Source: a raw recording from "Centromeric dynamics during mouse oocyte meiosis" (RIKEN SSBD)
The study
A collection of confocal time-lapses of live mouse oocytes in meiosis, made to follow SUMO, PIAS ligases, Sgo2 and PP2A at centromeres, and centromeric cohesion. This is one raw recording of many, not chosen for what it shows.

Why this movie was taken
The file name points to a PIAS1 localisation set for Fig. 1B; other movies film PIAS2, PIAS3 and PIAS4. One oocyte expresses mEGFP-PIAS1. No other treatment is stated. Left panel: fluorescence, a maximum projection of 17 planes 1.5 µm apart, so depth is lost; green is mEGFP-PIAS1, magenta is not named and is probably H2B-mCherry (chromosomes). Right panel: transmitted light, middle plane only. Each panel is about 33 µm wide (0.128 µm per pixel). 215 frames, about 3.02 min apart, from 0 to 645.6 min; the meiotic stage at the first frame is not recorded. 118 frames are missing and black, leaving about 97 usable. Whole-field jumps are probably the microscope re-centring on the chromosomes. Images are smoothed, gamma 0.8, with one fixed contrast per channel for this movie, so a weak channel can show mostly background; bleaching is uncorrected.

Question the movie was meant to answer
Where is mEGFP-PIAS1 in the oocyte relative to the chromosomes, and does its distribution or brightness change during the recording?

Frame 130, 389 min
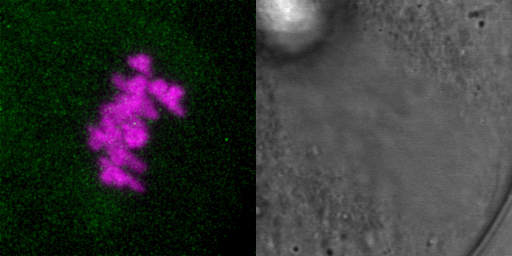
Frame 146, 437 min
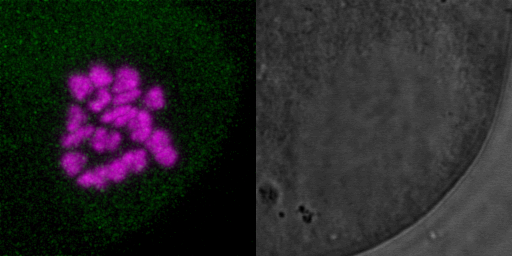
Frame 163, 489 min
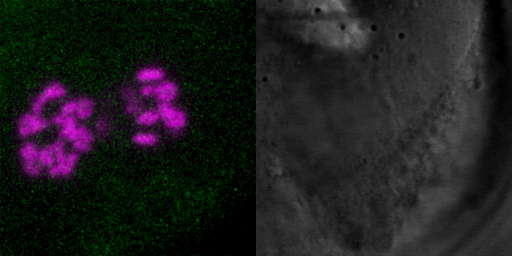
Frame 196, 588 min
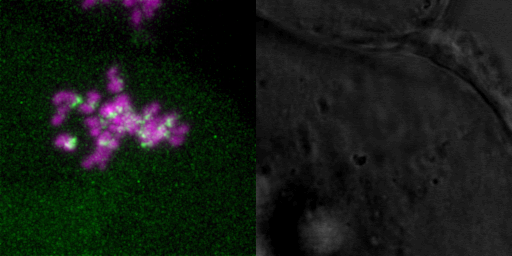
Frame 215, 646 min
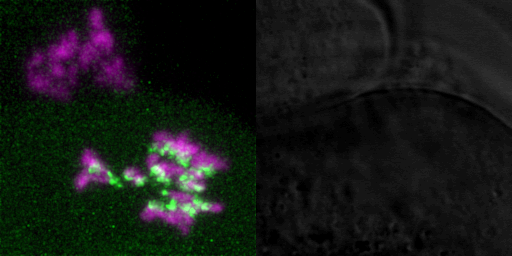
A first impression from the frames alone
PIAS1 goes from undetectable on chromosomes through meiosis I to strong foci on dyads within about 25 min of anaphase I. Seen: no repeatable foci form on bivalents from breakdown of the germinal vesicle to anaphase I, even at 422-459 min when bivalents are well resolved. Foci are faint by 525 min, distinct by 531-543 min and strong by 624-646 min, while nearby cytoplasm rises only slightly late on. Inference: binding sites or PIAS1 affinity probably change, rather than supply alone. In the notes, four oocytes of this set gain foci at about 475-525 min of recording whatever their stage, and two do so on still-joined bivalents. A timer (maturation time, a kinase or SUMO state, or reporter build-up past a threshold) is therefore as likely as a meiosis I/II switch.

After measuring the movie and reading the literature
PIAS1 can load on egg centromeres before anaphase
In all four mouse eggs filmed, a fluorescent SUMO-attaching enzyme (PIAS1) gathers as bright dots on the chromosomes about eight hours into the recording; two had divided about an hour earlier, but one had not yet divided and one never did, so finishing the first division is not strictly needed for the dots.

What could not be tested comes first: nothing here blocks anaphase, changes dose or shifts the time of resumption, and the source paper could not be opened. Cause and mechanism are therefore inference.

The foci are real. In the main oocyte the focus signal is at baseline to 506 min, clear at 525, and about tenfold higher by 646. Late polar body chromosomes are as magenta as the egg's but nearly without green foci, so this is not bleed-through. Homologues start to part at about 465-471 min, so the delay is 40-60 min, not 25; a gap in frames hides the exact start. 'Undetectable' means fainter than about a seventh of the final, near-clipped foci.

The reader doubted a simple meiosis I/II switch, and 2 of 4 oocytes support that doubt. L11 has foci at bivalent ends by about 476 min and divides at about 526. L9 stays a single filled plate to 657 min yet builds 34-36 foci in two rows at the poleward tips of joined bivalents, close to the 40 expected. The other 2 of 4 (main, L3) load 55-60 min after anaphase. Onsets fall within 39-48 min of each other at every threshold from z 2 to 6. One PIAS2 oocyte also loads before anaphase; one PIAS4 oocyte shows only diffuse chromatin label.

Several measurements go against a timer. Both oocytes that divided promptly load only afterwards. The two that load without division are atypical: one late with an off-plate chromosome, one undivided. Both also carry transient foci at about 80-100 min, perhaps from a large released nuclear pool. In L11 the cytoplasm brightens before and during loading (23 to 44), though in the main oocyte and L3 it is no higher at onset than before. L9's plate turns edge-on around its onset, so that time is unsafe; the later tenfold growth is not explained by turning. All oocytes share one clock, so time since resumption, injection or imaging cannot be separated.

The maximum projection can merge foci but cannot create paired rows at bivalent tips; missing frames blur onsets by up to about 20 min.

The headline, PIAS after anaphase, is almost certainly the source's own point (Ding 2018, known from citing paper PMC12436617). Centromeric SUMO2/3 in meiosis I is already in a review. What is left as new is narrow: overexpressed PIAS1 can load on undivided bivalents, in 2 of 4 oocytes. It is a caveat worth a metaphase I arrest experiment, not a discovery.

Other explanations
1. Post-anaphase switch as the only trigger: fits 2 of 4 (L15, L3), contradicted by 2 of 4 (L9, L11) and by the PIAS2 oocyte. 0.07. Anaphase as accelerator or main trigger at normal dose, with leakage in delayed oocytes: 0.35.
2. Reporter build-up past a threshold: contradicted in L15 and L3 (cytoplasm no higher at onset); not excluded in L11, where it rises before and during loading. In L9 cytoplasm at onset (31) is below 340-420 min (37). Slow maturation of the fusion is open. 0.13 overall.
3. Dose leak in L9 and L11: both show early foci. The rough gain estimate puts L3's nuclear pool highest, but it is too uncertain to rank. 0.25 as contributor.
4. Optics: L9's plate turns edge-on at about 474-519 min (width 13.8 to 6.6 µm), overlapping its onset, so its exact onset is unsafe; the foci then grow about tenfold at constant width. L11 does not turn. Transmitted light falls in all PIAS1 movies from about 350 min, unexplained. 0.03 as cause of the foci.
5. L9 in meiosis II: no second chromosome set and joined bivalents in every surviving frame viewed. 0.02.

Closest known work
Nearest opened: PMC12436617, which cites Ding 2018 for the SUMO pathway and PIAS being required to maintain pericentromeric cohesin after anaphase I, targets unknown. Same: protein family, place, cell. Left as new: PIAS1 foci on undivided bivalents in 2 of 4 oocytes, near the same clock time as in divided ones.
PMC8206635 (opened): review placing SUMO2/3 at centromeres in mouse MI and MII, so centromeric SUMO before anaphase is known; no PIAS1.
PMC8629431 (opened): MI/MII centromere state is carried by the chromosomes and depends on separase; no PIAS; a contrast.
PMC9194678 (opened): SUMO at pericentromeric heterochromatin in maturing oocytes; no PIAS1 time course.
PMC11496499 (opened): SUMO-2/3 with Aurora B in pre-MI, MI, MII oocytes; no PIAS result seen.
PMC1762334 (opened): PIAS4 acts before anaphase in human mitosis; different member and division.
PMC5222697 (abstract only): worm PIAS acts in meiosis I on the ring complex.
Ding 2018: not opened.

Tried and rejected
Bleed-through (polar body). Supply threshold: rejected in L15 and L3, not in L11. Threshold dependence of onset: order and L11-before-anaphase survive, L9's and L3's exact onset does not. Simulated spots: first detector insensitive, replaced. Dose ranking by noise gain: too rough. Dark-noise drift as a gain check: uninformative because the darkest region changes as the oocyte edge enters the field. Early foci in L11 and L9 inflate baselines, so these start at 120-130 min. Finding the source paper: four searches failed.
Projection and data loss: depth is lost, so overlap can hide or merge foci (35 counted, 40 expected), but an axial sum cannot make paired rows at bivalent tips. About half the frames are missing, which blurs onsets by up to about 20 min and could hide brief early foci; gamma, smoothing and clipping distort amplitudes, not their presence.

